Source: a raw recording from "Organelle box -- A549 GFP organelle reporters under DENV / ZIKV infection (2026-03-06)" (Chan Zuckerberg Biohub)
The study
Live human lung adenocarcinoma cells (A549), each well carrying one GFP-tagged organelle marker (MAP4, TOMM70, VPS35, ATG101, ATP1B3 or PEX3), were imaged in 3D every 6 h on a spinning-disk confocal, in two uninfected wells, a dengue-virus well and a Zika-virus well per marker.

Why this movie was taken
It is one of 8 Zika fields (well D4) with the ATG101 marker, in a collection made to follow organelles under infection; it was not chosen for what it shows and may be uneventful. Left: GFP-tagged ATG101, a marker for autophagosome formation sites, as a maximum projection that may miss part of the cells' depth (gamma 0.7, fixed contrast, brightest parts can saturate). Right: label-free phase, one plane. 0.353 µm per pixel. Only 4 frames, at 0, 6, 12 and 18 h after the first; filming began a few hours after virus was added, exact delay and dose not given. No channel shows which cells are infected. Cells can move, divide or detach unseen between frames; bleaching, drift and focus are uncorrected. Fields of one well may overlap and are not independent replicates.

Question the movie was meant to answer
Do the ATG101-GFP signal, its distribution, or the cells' shape and number change over 18 h in a Zika-virus well, and does any change differ from uninfected wells?

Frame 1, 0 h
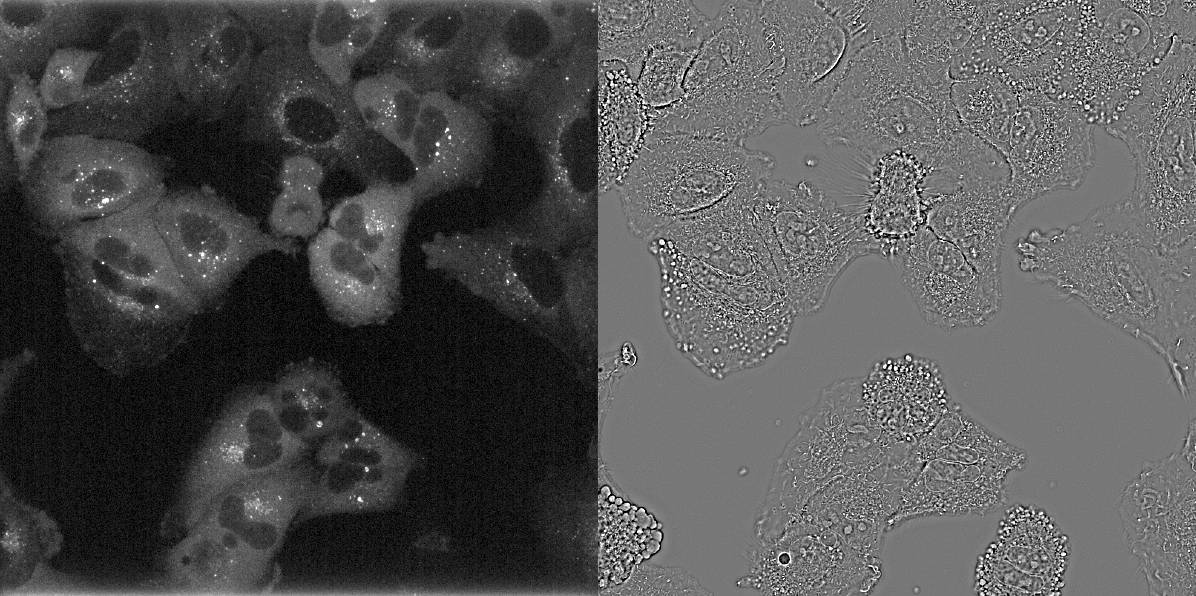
These A549 cells hold ATG101 mostly in the cytosol, with a smaller share concentrated at discrete sites. ATG101 pairs with ATG13 in the ULK1 kinase complex, which also contains FIP200. From other work, nutrient-rich cells keep this complex largely dispersed through mTORC1 activity, while starvation or stress gathers it on ER-associated membranes to start autophagosomes. Zika virus replicates on remodelled ER, and in other cells its proteins have been reported both to induce autophagy and to counter parts of it, so the marker could shift either way.

A few hours after virus addition, most cells show diffuse cytoplasmic ATG101-GFP around darker nuclei, plus puncta, often clustered beside the nucleus. Some foci are large and bright; they may be formation sites, but aggregates or autofluorescent lysosomes are possible. Marker level varies between neighbours, so brightness alone cannot reveal infection.

Most cells are spread in epithelial islands separated by bare substrate. A few are compact and granular or blebbed: one retains retraction fibres and has few puncta, suggesting rounding for division or detachment, and another near the lower edge has almost no GFP signal, perhaps from lost marker or incomplete depth coverage. With no infection marker, this is a starting state, not evidence of a viral effect.

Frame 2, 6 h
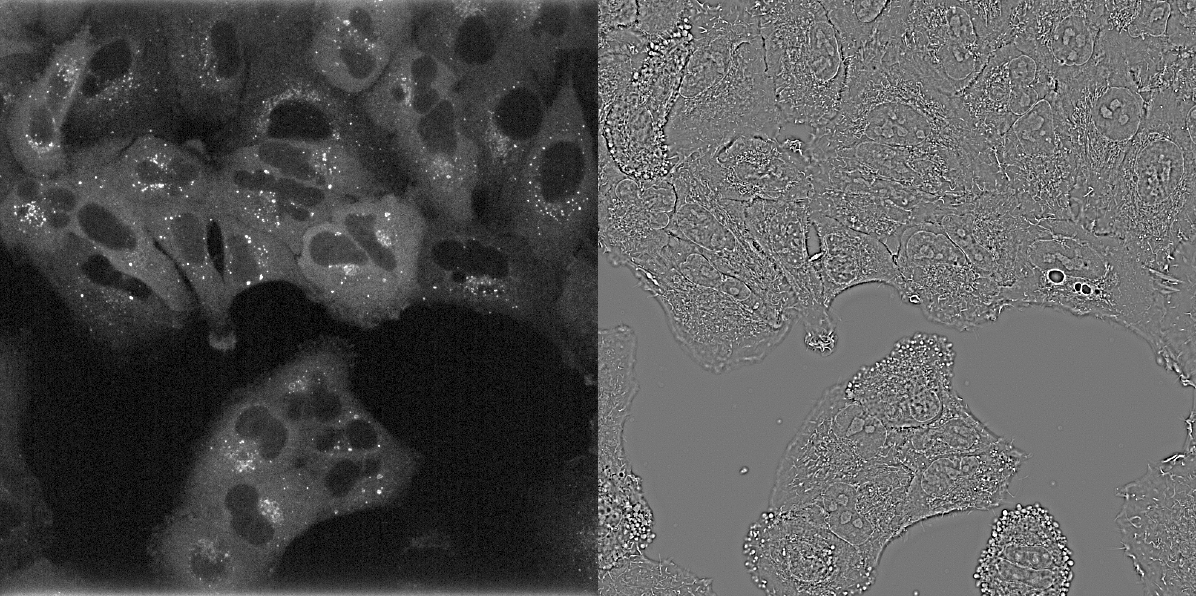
The cells remain motile and mostly well attached, and ATG101 makes no wholesale move from cytosol to puncta. Bright puncta are about a quarter more numerous per area of cell than at 0 h, yet they still hold only 1-2% of the marker; flatter, better-focused cells could account for some of that rise. The upper cells have spread and moved together, closing most gaps in their island. The compact cell with retraction fibres is gone. Flattened cells with paired, elongated nuclei and similar GFP levels now occupy its place, so it probably divided; its figure-eight outline at 0 h fits late division better than detachment, although the link is inferred across 6 h.

Puncta still vary from cell to cell, with clusters beside nuclei in many of them. One cell at the island's right edge has gained several sharply bounded round bodies, probably vacuoles. The largest, about 5 µm across, excludes GFP, and the smaller ones lie amid ATG101 puncta. Zika causes vacuolation in other cells, but swollen endosomes, macropinosomes or large lipid droplets could look the same. A similar body in a cell at the base of the lower island at 0 h is no longer seen.

Granular margins come and go: the compact cell atop the lower island has begun to flatten, though its edge is still beaded, while one at the base has developed a beaded edge. This suggests reversible shape change rather than progressive death.

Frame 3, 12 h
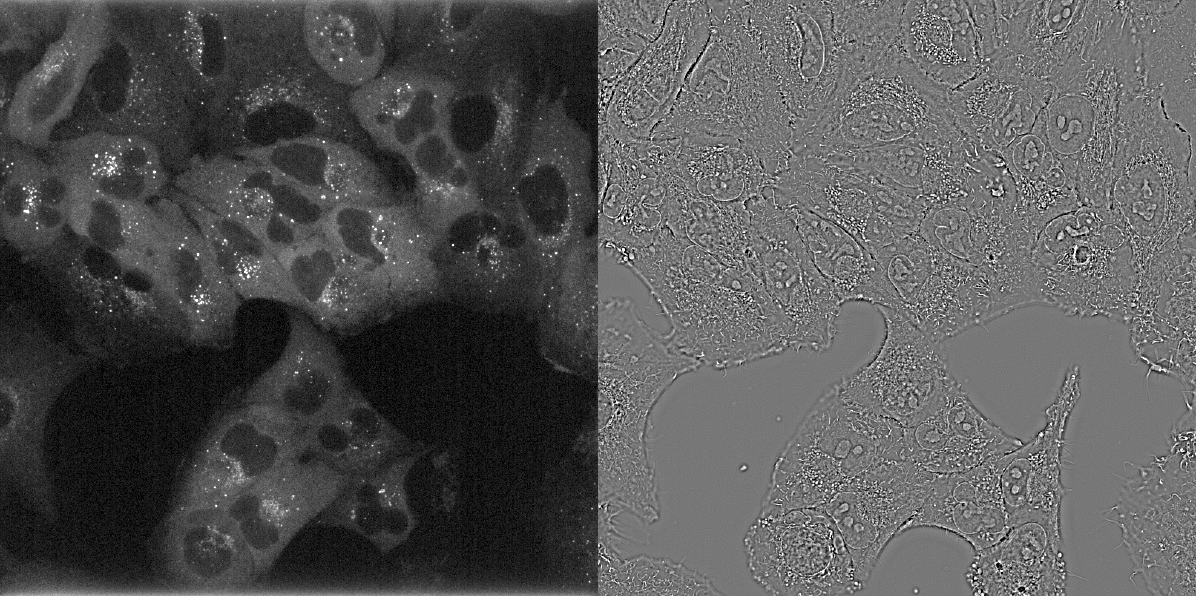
Several upper-island cells now gather ATG101 beside the nucleus. Puncta that were more scattered at 6 h form compact clusters, and a few cells hold them within a rounded, hazy GFP zone. The brightest puncta are more tightly grouped, but their number per area of cell rises only slightly, so regrouping outweighs new recruitment. Some adjoining nuclei are indented, as if pressed by a crowded perinuclear compartment. In A549 cells, Zika replication sites collect on one side of the nucleus, at the microtubule-organizing center, inside a vimentin cage (PMC13288479), so infection is a plausible cause. Ordinary traffic of autophagic or lysosomal structures toward the centrosome could look similar; perinuclear clusters and lobed nuclei were already present at 0 h. Clustering also does not by itself show greater autophagic flux.

The vacuolated cell now has one prominent vacuole, replacing several separate ones; fusion is possible but unseen. ATG101 puncta crowd around it and the nucleus curves over it. That could be autophagy machinery gathering at a stressed organelle, or puncta packed into the same perinuclear space.

The cells remain vigorous: the lower island's apex has reached the upper island. The low-GFP region near the lower edge, which held two closely packed nuclei, has opened out: one nucleus now lies at the base of a long process, while the other lies in a part that still has some beads. This supports reversible rounding rather than a course toward death.

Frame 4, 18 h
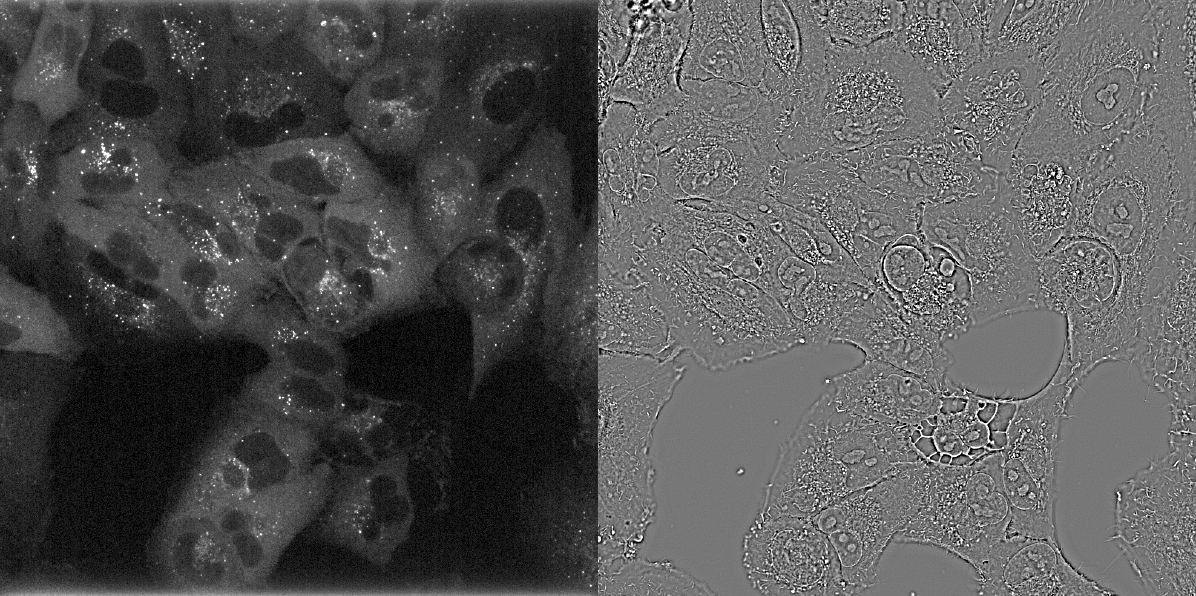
One binucleate cell near the lower island's apex, spread and free of vacuoles 6 h earlier, has drawn its cytoplasm and ATG101 puncta in around its nuclei and become ringed by large, clear, polygonal compartments. These look like swollen vacuoles pressed together and are nearly free of GFP. In other cells, Zika causes comparable vacuolation from swollen ER, sometimes before death (PMC6971992), so a late viral effect is plausible. The compartments are not simply bare substrate, since they keep faint GFP and texture; still, gaps in a retracting cell lying over its low-GFP neighbour, or swollen endosomes, could look similar, and infection is unmarked.

Next to it, the apex cell has given way to two cells with a border between them and one elongated nucleus each, at similar GFP level: probably a division, unseen between frames. Proliferation therefore seems to continue beside the altered cell.

Two upper-island cells now have smooth, rounded outlines, with neighbours curving around them. They may be rounding, lying over neighbours or being engulfed. The central one is probably a cell that lay flat at 12 h, as its nucleus and ATG101 cluster keep their arrangement. The other occupies the vacuolated cell's position, but its prominent vacuole is gone.

Perinuclear ATG101 clusters persist, though some have loosened, arguing against steady field-wide recruitment. Most cells remain spread and the islands have joined more broadly, but the 12 h picture of vigour no longer fits every cell. This field alone cannot separate viral effects from ordinary variation.

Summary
ATG101 works with ATG13, FIP200 and ULK1 to start autophagosomes. From other work, stress gathers this complex from the cytosol onto ER-associated sites. Here ATG101 stays mainly cytosolic from 0 to 18 h: puncta, often beside the nucleus, hold only 1-2% of it. Bright puncta per area of cell rise by about a quarter from 0 to 6 h and then nearly level off. By 12 h, several upper-island cells hold compact perinuclear clusters, and some of these are looser at 18 h. Recruitment therefore looks modest and variable between cells, and puncta alone do not report autophagic flux.

The A549 cells meanwhile keep moving, spreading and probably dividing. A compact figure-eight cell at 0 h gives way by 6 h to flattened cells, and the lower island's apex cell gives way by 18 h to two neighbours. The islands meet by 12 h and join more broadly by 18 h. Cells with beaded margins at 0 and 6 h later spread, so that state can reverse. Vacuoles appear in one right-edge cell at 6 h, are replaced by one prominent vacuole ringed by ATG101 puncta at 12 h, and are not recognisable at 18 h. At 18 h, a lower-island cell is ringed by clear compartments, and two upper-island cells have rounded outlines. There is no field-wide death.

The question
The movie answers this partly. Typical GFP brightness within cells stays within about 7%, with no sustained field-wide change; bleaching and focus limit that reading. Distribution changes in some cells, most clearly as perinuclear clustering from 6 to 12 h. Shape changes include spreading and island joining (cell cover rises from about three-quarters to nine-tenths of the field over 0–18 h), vacuolation (6, 12 and 18 h) and rounded outlines (18 h). Cell number shows no obvious loss and two probable divisions (0–6 h and 12–18 h), but overlap and movement across the borders prevent a reliable count.

Four uninfected fields from two wells of the same experiment also show diffuse ATG101 with perinuclear puncta, lobed or paired nuclei, beaded margins, smooth round outlines and growing cell cover, so none of these alone marks infection. Bright puncta per area rise over 18 h by about a third here and a half in one sister Zika field, against 3–22% in the uninfected fields. This field started lowest, however, and its 18 h level barely exceeds theirs. Clustering is likewise at or just above the top of their range at 12 and 18 h. A small Zika effect is possible but not established: fields of one well are not independent, and infection is unmarked. No cell with such polygonal compartments stood out in the uninfected fields, but one such cell here proves little.

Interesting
1. One lower-island binucleate cell becomes ringed by clear, GFP-poor compartments between 12 and 18 h, with its ATG101 puncta kept close to the nuclei. This could be virus-associated ER swelling, swollen endosomes, or gaps in a retracting cell that lies over its low-GFP neighbour. Faint GFP and texture inside them argue against bare holes. I am confident of the compartments, not of their origin. ER and endosome markers, a dextran uptake test and staining for viral envelope or double-stranded RNA would separate these.

2. An upper-island cell at 18 h has a smooth circular boundary with a neighbour curved around it and ATG101 puncta inside. It could be a cell inside a cell (entosis), or simply rounding or overlap. Confidence is low. The existing 3D stacks, a membrane label and minute-scale imaging could show enclosure; ROCK inhibition would test entosis.

3. Many cells show several nuclear lobes or separate nuclei already at 0 h, before the clearest ATG101 clustering, and uninfected cells do too. Polyploidy or failed cytokinesis in this line is therefore more likely than a viral cause; indentation by perinuclear compartments may add to it later. Confidence is moderate for the shapes, low for the cause. DNA and lamin staining in infected and uninfected wells would test this.

